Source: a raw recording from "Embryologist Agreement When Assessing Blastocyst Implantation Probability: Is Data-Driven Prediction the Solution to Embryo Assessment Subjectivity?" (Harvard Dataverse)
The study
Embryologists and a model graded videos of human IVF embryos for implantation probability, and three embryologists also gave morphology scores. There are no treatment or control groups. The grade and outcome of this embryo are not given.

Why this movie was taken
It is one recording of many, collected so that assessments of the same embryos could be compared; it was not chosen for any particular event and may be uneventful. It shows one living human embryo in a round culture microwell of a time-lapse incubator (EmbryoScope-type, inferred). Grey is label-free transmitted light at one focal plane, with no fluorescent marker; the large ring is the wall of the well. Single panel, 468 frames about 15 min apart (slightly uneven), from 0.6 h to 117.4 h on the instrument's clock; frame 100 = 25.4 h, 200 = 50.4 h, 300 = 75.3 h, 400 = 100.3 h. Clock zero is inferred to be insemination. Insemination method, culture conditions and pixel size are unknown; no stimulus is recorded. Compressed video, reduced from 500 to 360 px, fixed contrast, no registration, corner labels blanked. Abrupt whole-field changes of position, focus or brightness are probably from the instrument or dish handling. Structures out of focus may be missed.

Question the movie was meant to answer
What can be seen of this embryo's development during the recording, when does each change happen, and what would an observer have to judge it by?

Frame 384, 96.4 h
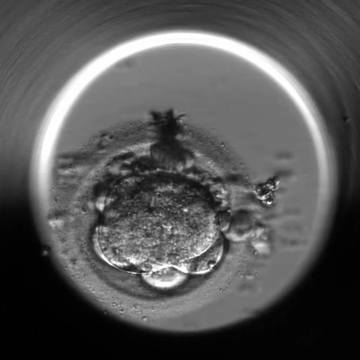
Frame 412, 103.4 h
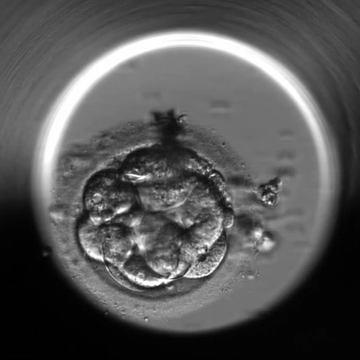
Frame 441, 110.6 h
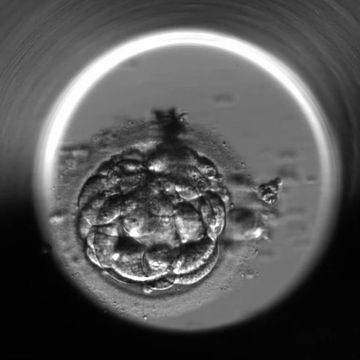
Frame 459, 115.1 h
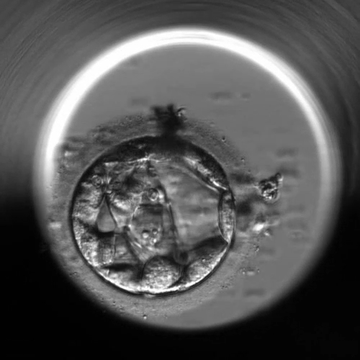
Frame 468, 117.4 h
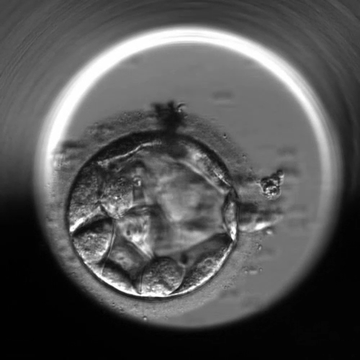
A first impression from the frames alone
A cell of about one-sixteenth egg volume is still undivided at 107-108 h, while the embryo is already making fluid. Seen: at 107.1 h this cell is nearly spherical and about 0.4 times as wide as the original egg (rough reading of reduced frames). It splits at 108.6-108.9 h. The rounded rim cell at 115-117 h is about 0.31-0.34 egg widths. Known: cleavage divides the egg without growth. Inference: the large cell has one-fifteenth to one-sixteenth of the egg's volume, so it had probably completed only four divisions by 108 h. The later rim cell fits roughly the fifth round. Some cells at 100.6 h already look about 0.3 egg widths, so this cell lags by about one division. Cell size may therefore reveal division number here where cells cannot be counted, and may explain the few, thick trophectoderm cells.

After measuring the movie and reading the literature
A large undivided cell in an early blastocyst
While this human embryo was already filling with fluid, one roundish cell about 0.4 egg-widths across seemed to stay undivided until about 109 hours, but its width in a single-plane film cannot tell us whether it had divided three, four or five times.

What fails comes first. Cell width does not reliably count divisions in this film. Traced by the same method, one 8-cell-stage cell of this embryo is 0.42-0.44 egg-widths over eight frames instead of the expected 0.50, and another is 0.52. The cell of interest is 0.41-0.425. Depth, nuclei and lineage, the tests that would settle its division number, cannot be obtained from one compressed focal plane.

What is seen concerns one cell in one embryo. As fluid begins to collect, a single granular cell bulges from the wall-side flank from about 105 h (frame 418) and is nearly circular by 106.4-107 h. On clean frames it is 56.6-58.5 px wide against an egg of about 138 px; an arc fit gives 0.39-0.42. If a sphere, it holds about one-fourteenth of the egg, plausibly one-eleventh to one-seventeenth. The first reader's width is right. By 107.6-108.4 h it is a tear-drop with a stalk to the wall, so 'nearly spherical' holds only for part of the time.

At 108.6 h it is rounded with a dark centre; one frame later two lobes lie in its place. This looks like mitosis, and the well ring moves no more than 0.4 px per frame, so it is not a stage jump. But the whole embryo collapses in the same half hour, by roughly a fifth in outline, bringing other cells into the plane. An oval cell at 113 h traces at one-thirty-second to one-thirty-sixth of the egg, as a daughter should, but traces a little earlier were larger and the cell cannot be followed through the collapse.

I read this as ordinary asynchrony: about 80% that it is one cell dividing at about 108.9 h, about 50% that it had completed exactly four divisions. Single-plane projection could itself mislead, by hiding depth or merging overlapping cells. Why it was late, if it was, is untested, and so is any link to few, thick trophectoderm cells.

None of three other embryos showed such a cell beside fluid at the frames checked (0 of 3); SIXD_1192 had cells of 0.32-0.43 at 99-101 h, before its cavity.

The nearest paper opened, PMC7571684, already documents division order within the human fourth round; PMC11151110 states that such clinical films do not allow accurate cell volumes. What remains is one illustrative example. The dataset record does not mention it, and the source paper could not be opened.

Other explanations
(a) Third-round cell, even further behind: about 20%. For: right-hand 8-cell-stage cell traced at 0.42-0.44. Against: arc fits 0.39 at f430 and f433; several other 8-cell-stage fits 0.47-0.52.
(b) Fifth-round or otherwise unequal product, size misleading after unequal division or fragment loss: about 15%. For: visible fragmentation and unequal cells. Against: larger than the later rounded cells measured (0.31-0.34).
(c) Two overlapping cells or a small cluster read as one: about 10%. For: internal arcs on the flank before f417; the two lobes at f434 could be revealed by the collapse. Against: no internal boundary f424-432.
(d) Polyploid, or failed cytokinesis/re-fusion: about 5%. Arc-bounded bodies at f413-416 become one outline by f417-418, which focus and overlap also explain; nuclei not resolved.
Flattening in depth is a measurement error affecting the best reading, (a) and (b). Instrument jump: excluded for f416-440 (ring shift at most 0.4 px).

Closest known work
Nearest: PMC7571684 (opened): human time-lapse of the order of the eight divisions from 8 to 16 cells; late dividers rarely join the inner cell mass. Same: order/asynchrony within the fourth round. Differs: no late cell beside a cavity in the passages read, no sizes. Left as new: only this single example of a large cell beside fluid.
PMC11151110 (opened, find passages): mid-point area as a proxy for blastomere size in 83 two-cell human embryos; states that clinical EmbryoScope movies do not permit an accurate measure of cell volume. Differs: two-cell stage, multi-focal, size not used to infer round.
PMC5575028 (opened): cleavage subdivides egg cytoplasm into proportionately smaller cells; studies arrested embryos and cells excluded from blastocysts. Differs: this cell is inside the wall.
PMC6334947 (opened): fewer trophectoderm cells per area go with more contractions; relevant to the collapse only.
PMC9174281 (abstract only): asynchronous 4-8-cell division linked to delayed compaction (mouse).

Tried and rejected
Cell width as a division counter: rejected as unreliable here, because traced 8-cell-stage cells (0.42-0.52) overlap the big cell (0.41-0.425). My first by-eye reading of SIXD_1192 cells (0.38-0.42) was replaced by traces (0.32-0.43). Failed fits, not used: closed traces at f421-423 and f432; arc fits at f424, f295, f402, daughters and rim; oval-cell traces at f443-450, and whole-embryo outlines at f427, f428, f436. Tests that could not be run: z-stack volume, nuclear count, lineage; tracing the cell before f417 fails because cells overlap in the morula.

